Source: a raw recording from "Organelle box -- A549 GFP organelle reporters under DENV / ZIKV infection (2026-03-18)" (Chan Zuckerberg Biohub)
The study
Live A549 human lung adenocarcinoma cells, each well carrying one GFP-tagged organelle marker, are imaged in 3D every 6 h under dengue virus, Zika virus or no virus (two uninfected wells). Filming began a few hours after virus was added to the infected wells; no dose is given.

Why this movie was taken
It is one field of an uninfected control, well B2, among 16 uninfected, 8 dengue and 9 Zika fields with this marker, collected for comparison between conditions. Nobody chose it for what it shows. Left panel: GFP-TOMM70 (mitochondrial outer membrane), spinning-disk confocal, maximum projection that may not span the cells' whole depth, reduced in size, gamma 0.7, fixed contrast, brightest parts can saturate. Right panel: label-free phase of the same field, one plane, reconstructed from brightfield. Nucleus and membrane predictions are not shown. Only 4 frames: 0, 6, 12 and 18 h after the first; 0.353 µm per pixel. Cells can move, divide or detach unseen between frames. Bleaching, drift and focus are uncorrected. Fields of one well may overlap and are not independent replicates.

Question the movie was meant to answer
Without virus, what do the mitochondrial marker and the cells look like over 18 h, and what, if anything, changes, as a baseline for the infected wells?

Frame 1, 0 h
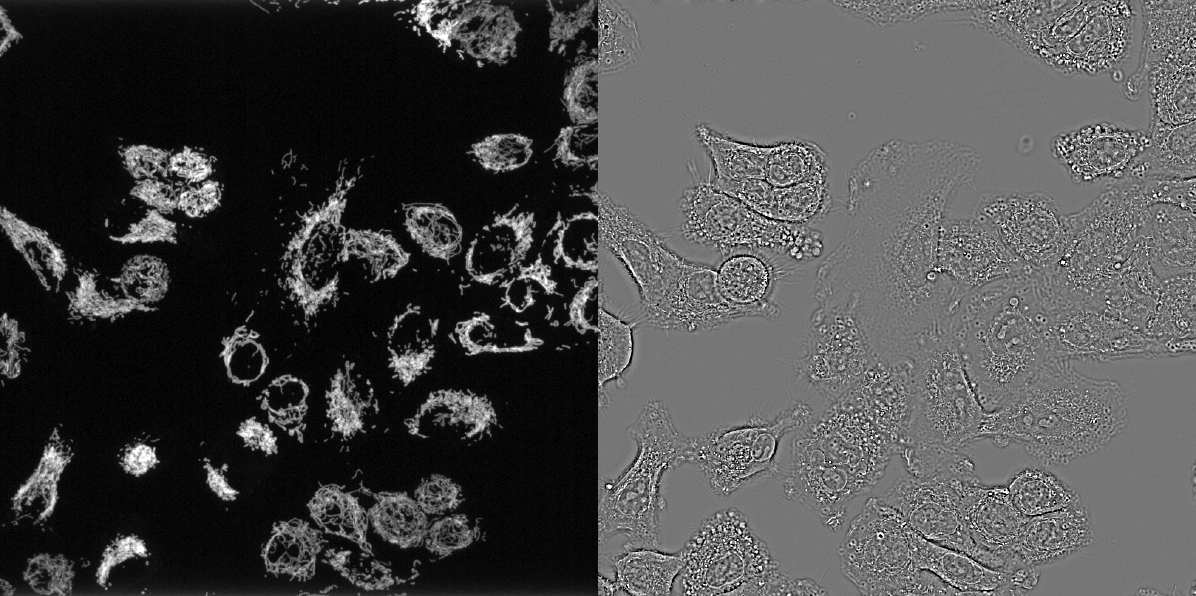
These A549 lung carcinoma cells carry GFP-tagged TOMM70, an outer-membrane receptor that hands incoming proteins, notably inner-membrane carriers, to the mitochondrial import machinery. The marker therefore outlines mitochondria but does not report membrane potential or respiration. In cells generally, fusion and fission set mitochondrial length, and motors on microtubules place mitochondria where they are needed. Flaviviruses can alter this balance in other work, and TOMM70 also links to antiviral MAVS signalling. This virus-free field shows how much variation growth, crowding and movement produce on their own.

The culture is subconfluent, with spread cells joined in patches beside open substrate. Most cells hold tubular mitochondria packed around the nucleus, often more heavily on one side. The large central cell extends a broad, thin lamella in phase, yet only scattered short mitochondria reach into it. Some neighbours have long filaments crossing the nuclear region, while others show little more than a perinuclear ring; cell shape probably contributes, as could projection depth. Short and long forms already coexist, so short mitochondria alone would not indicate infection. One cell in the left patch is rounded but retains a filamentous network; it may be preparing to divide or be weakly attached, and this frame cannot decide.

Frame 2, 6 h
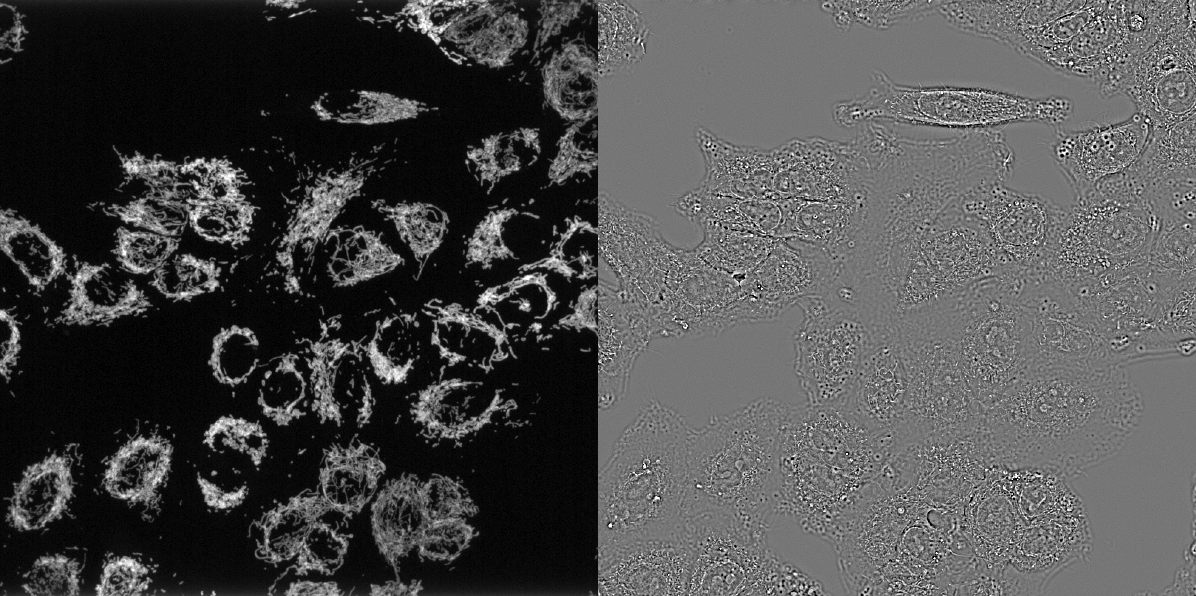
The uninfected cells spread over these 6 h, and their mitochondria spread with them. In the left patch, compact TOMM70-marked networks have opened into broader meshes, covering about a quarter more area at nearly unchanged total signal, which fits redistribution rather than added mitochondria. Cell-free substrate falls from about 29% to 21% of the field. The phase outlines also lose their strong relief, but a focus shift probably adds to that. The rounded cell is gone, yet the patch still holds about seven networks, so re-spreading fits better than division, although unseen movement leaves this open. Adhesion and microtubule-based transport probably drive the rearrangement, and a flatter cell also exposes more of its network in projection.

Elsewhere the mitochondria shift sides: the central lamella cell's perinuclear ring has become a dense oblique band, probably as its nucleus or neighbours moved. Of two adjacent ring-bearing cells, the upper one, whose ring was mostly smooth, now looks knobbly and thicker. Its neighbour already had loops and swellings at the start and keeps them, so the two do not show one shared change. Fission or mild swelling could explain the first, and such shapes can arise without virus. An elongated cell now occupies open substrate, probably by migration, though its origin was not captured.

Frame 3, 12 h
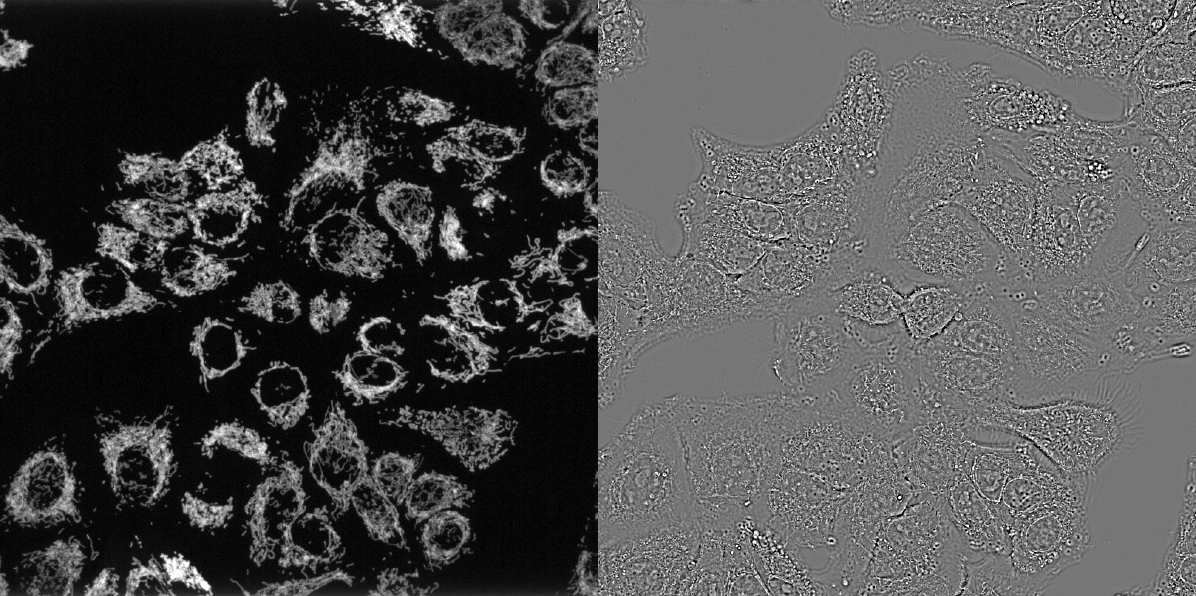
The uninfected culture is filling its open substrate through migration and probably proliferation, leaving about 15% of the field free. More separate TOMM70-marked networks are present, and two small, adjoining cells with strong phase edges and compact mitochondria now sit below the central cells. They are probably recent daughters re-spreading, although no mitosis was captured and migration remains possible. The elongated cell is no longer recognisable on the open substrate; cells now stand on either side of its former place, but their ancestry is unresolved.

The lamella cell has pushed its thin sheet roughly 25 µm further, into the space the elongated cell had occupied, and more short mitochondria fan toward that edge, probably carried along microtubules.

Near the lower right, what is probably the previously broad cell has narrowed and left fine retraction fibres at its margin, with short mitochondria throughout its body. Simple retraction or the start of rounding for division could explain this.

The upper ring-bearing cell now appears to carry mostly slender tubules again, so its knobbly form looks reversible rather than progressive damage. Its neighbour still holds a cluster of looped, bulbous mitochondria beside the nucleus. Mitochondrial form thus tracks individual cells here, with no field-wide fragmentation.

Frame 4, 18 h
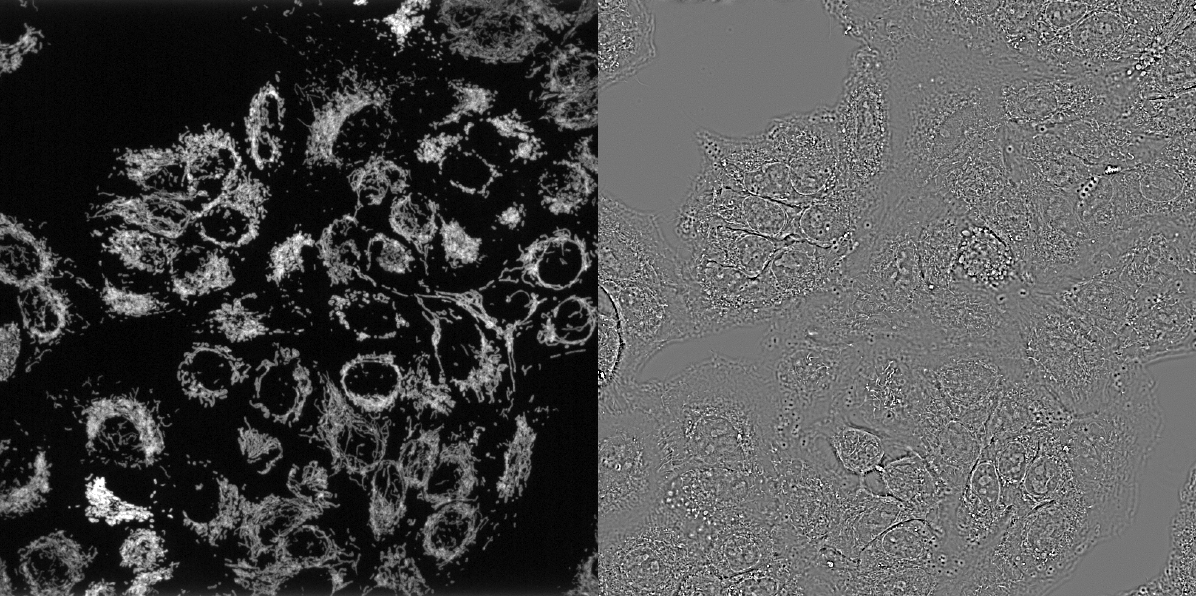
The uninfected culture closes up further as its cells spread, leaving only about 11% of the field free, while its mitochondria stay varied. The two small cells with strong phase edges are no longer distinct, which fits re-spreading after division. A new pair like them sits among the lower cells, and a cell at the left border has rounded up with densely packed mitochondria, perhaps to divide; proliferation remains likely, though no mitosis was caught. The narrowed lower-right cell is probably now bordered by broad lamella, suggesting that its retraction was transient.

On the right, the branched mitochondria already present now form strands tens of micrometres long reaching far from the nuclei, probably through fusion and microtubule-based stretching. Close beside them, one central cell carries a broken ring of separate, short and globular mitochondria around its nucleus. Both extremes thus occur in virus-free neighbours. The ring-bearing pair, if correctly followed, now both carry looped or short forms.

One lower-left cell holds short, thick-looking, very bright mitochondria. A similarly bright, vesicle-laden cell stood about 30 µm away near the lower border 6 h earlier, so it probably migrated. High reporter expression or stress could explain it, but about a sixth of its signal is saturated, which exaggerates thickness. Such isolated cells, and a rounded, vesicle-filled one near the centre, belong to the virus-free baseline.

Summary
TOMM70 lies in the outer membrane and helps import proteins, so the marker maps mitochondrial shape and placement, not function. Fusion, fission, microtubule transport and cell shape normally set that pattern. At 0 h, A549 cells form patches beside open substrate; some are compact or rounded, and most have perinuclear tubules. By 6 h the left patch has spread and its networks cover about a quarter more area, probably through adhesion and transport, although flattening alone exposes more network. By 12 h more networks occupy the field, short mitochondria fan into the central cell's lamella, which has advanced roughly 25 µm, and two small adjoining cells suggest a recent division. By 18 h gaps have narrowed further, another small pair appears and a cell at the left border has rounded up. Cells on the right carry long, branched strands, a cell beside them has a broken ring of globular mitochondria, and a lower-left cell is crowded with short, very bright ones. Migration, spreading and probable proliferation thus reshape the culture, and mitochondrial form varies from cell to cell without field-wide fragmentation.

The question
The movie answers it partly. Without virus, tubular networks, perinuclear rings, scattered short forms, knobbly forms and an occasional fragmented cell coexist. The main change is spreading and crowding: free substrate falls from about 29% to 21, 15 and 11% of the field, while the area marked by TOMM70 rises from 19 to 31%. Three other uninfected fields also fill in (44 to 27%, 43 to 30% and 23 to 3% free), and so does one dengue field (37 to 23%), so closure itself is not a sign of infection or its absence. Individual cells change shape, but no collective fragmentation or widespread cell loss is visible. Infected wells should therefore be compared at matched time and density, using many cells. Four frames cannot show fission, fusion, division or death directly, and one field cannot represent the well. Saturation and projection limit judgement of thickness and expression, focus probably weakens phase relief at 6 h, and membrane potential is not reported.

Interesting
At 18 h a cell with separate globular mitochondria sits beside cells with very long, branched strands. The shape contrast is clear; its cause is a guess, with cell-cycle stage or local stress both possible. Of the two ring-bearing neighbours, one seems to turn knobbly at 6 h and slender at 12 h while the other stays looped, which also points to control within single cells, though identity is inferred. Imaging every few minutes with a cell-cycle reporter would test this, and inhibiting DRP1 would test the role of fission.

Cells on the right carry thick-looking, smooth mitochondria from 0 h, before the long strands of 18 h. This could be a persistent cell state, or elongation increasing with crowding or nutrient depletion. The strands are clear, but thickness could not be resolved reliably and the cause is a guess. Lineage tracking, fresh medium, varied density and photoactivatable matrix GFP would separate these.

Short mitochondria enter the lamella cell's advancing sheet, most clearly at 12 h, perhaps supplying ATP locally. Their presence is clear, but transport and function are not. Fast imaging, Miro1 depletion and a local ATP sensor could test both.

